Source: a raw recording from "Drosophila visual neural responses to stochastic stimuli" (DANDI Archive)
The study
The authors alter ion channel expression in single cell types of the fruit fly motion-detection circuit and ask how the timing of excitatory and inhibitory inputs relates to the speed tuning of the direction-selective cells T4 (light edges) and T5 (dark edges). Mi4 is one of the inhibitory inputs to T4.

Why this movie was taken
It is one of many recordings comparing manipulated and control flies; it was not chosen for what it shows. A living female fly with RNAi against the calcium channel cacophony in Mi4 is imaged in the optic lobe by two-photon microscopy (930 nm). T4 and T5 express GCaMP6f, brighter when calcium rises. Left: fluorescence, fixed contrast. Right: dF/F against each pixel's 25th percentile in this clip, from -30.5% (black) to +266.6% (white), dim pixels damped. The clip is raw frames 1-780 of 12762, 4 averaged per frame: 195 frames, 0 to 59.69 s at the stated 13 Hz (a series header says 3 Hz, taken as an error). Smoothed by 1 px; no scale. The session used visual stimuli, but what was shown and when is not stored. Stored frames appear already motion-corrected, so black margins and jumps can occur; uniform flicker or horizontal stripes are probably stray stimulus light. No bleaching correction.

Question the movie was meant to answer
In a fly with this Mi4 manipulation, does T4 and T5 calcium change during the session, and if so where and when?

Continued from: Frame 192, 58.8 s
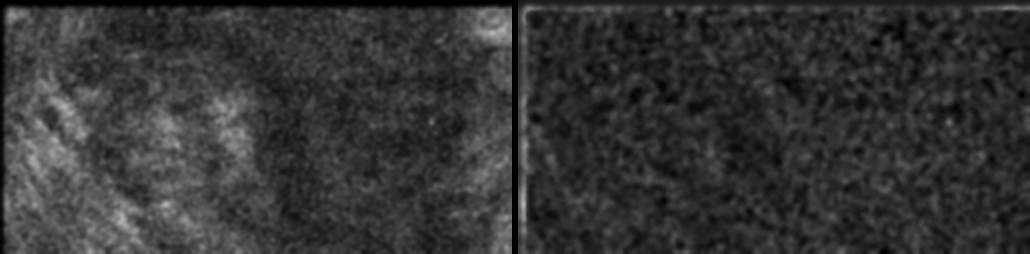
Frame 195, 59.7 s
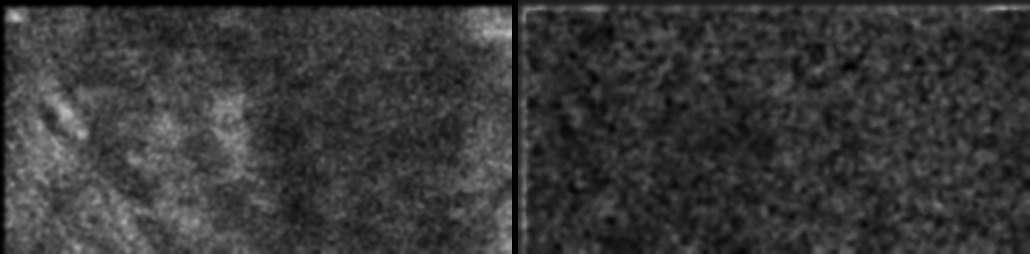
The striped neuropil's small response dies away, and T4/T5 calcium is close to rest when the clip ends, although the background light is still climbing. The even dF/F lift over the whole field, including the dimmer tissue, is that stray light. The inner cluster and upper margin had not responded by 59.7 s; the clip stops before the brightening is complete, so a later sweep cannot be excluded.

Over the minute, T4/T5 calcium did change in this Mi4-knockdown fly: in bouts starting near 8, 23, 32 and 45 s and a fifth, small one near 57 s. Each bout falls within a change of background light. The two strongest came with brightening and swept the neuropil in opposite orders, the later one driving the inner cluster hardest; the two weaker ones came with darkening. Light edges and then dark edges moving in opposite directions would probably explain this, with T4 leading the former and T5 the latter. Between bouts the cells fell quiet, so the knockdown causes no obvious continuous firing; whether it alters response size or timing needs the stimulus record and matched control flies.

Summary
T4 and T5 detect moving light and dark edges. In T4, inhibition that includes Mi4 input is timed against fast excitation, so that only some directions and speeds drive the cell strongly. GCaMP6f reports the resulting calcium.

These cells rested for most of the minute and were active in bouts that coincide with changes in an even background light, probably stray light from the stimulus screen. It rose from about 8.6 to 13.5 s, held, fell from 21 to 27 s, rose from 32.6 to 38 s, fell from 45.5 to 50.5 s and began to rise again near 57.5 s. Percentages here allow for this light. In the first brightening the striped neuropil responded from 8.0 to 11 s, then activity crossed the other neuropil from the upper margin (11.7 s) to the lower edge (13.8 s). In the first darkening a weak bout ran from 23.7 to 26.2 s, faintly in the same order. In the second brightening the striped neuropil again led (32.0 s), and a sweep ran the other way, from the lower edge (32.6 s) through the inner cluster (peak 33.5 s) to the upper margin (35.1 s). In the second darkening activity took that same reversed path (45.2-47.7 s). The striped neuropil rose weakly once more at 57-58.5 s. A brief rise also occurred at 0.3 s. Light and dark edges moving one way and then the opposite way would probably explain this, but no stored stimulus record confirms it.

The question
Yes: T4/T5 calcium changes in this Mi4-knockdown fly, as local, brief bouts. The best evidence is the two opposite sweeps at 11.7-13.8 s and 32.9-35.1 s, which keep a nearly constant pace and far exceed resting fluorescence in raw signal; shifting the resting tissue by as much as the brain moved could change it by only a few per cent. The 45 s bout is also clear in its order. The bout near 24 s is less certain, because it is weak and coincides with the largest movement. While the light was steady the cells were silent. Five other flies, two of them genetic controls, show much the same light timetable, and their activity too is concentrated in the changes. The knockdown's effect on size or timing cannot be judged from one plane in one fly. T4 and T5 are not separated by label, but light-going bouts are probably mainly T4 and dark-going ones mainly T5, given their known selectivity (PMC5582866).

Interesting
1. The inner cluster prefers one direction. It rises over 120% in the lower-to-upper light sweep (33.5 s) and about 30% in the opposite one (13.5 s); with darkening it rises nearly 30% against under 10%. Its processes may lie in a lobula plate layer where T4 and T5 share a preferred direction. Confidence is moderate, with one example of each kind. Repeated edges in four directions, with T4- or T5-specific drivers, would test it.

2. The striped neuropil leads each brightening (8.0, 32.0 and 56.9 s), whichever way the following sweep runs, and ignores both darkenings. It may hold T4 dendrites or neurites of several direction subtypes, or respond to light onset itself. The pattern is fairly clear, its cause unknown. Anatomical markers and receptive-field mapping would distinguish these.

3. Brightening drives much more of the tissue than darkening. Losing Mi4 inhibition could enlarge T4 responses in this way, but both control flies show the same asymmetry, so it may simply reflect the stimulus, the plane or the expression. Confidence that the knockdown causes it is low. Comparing T4 and T5 responses to matched edges across many knockdown and control flies would test it.

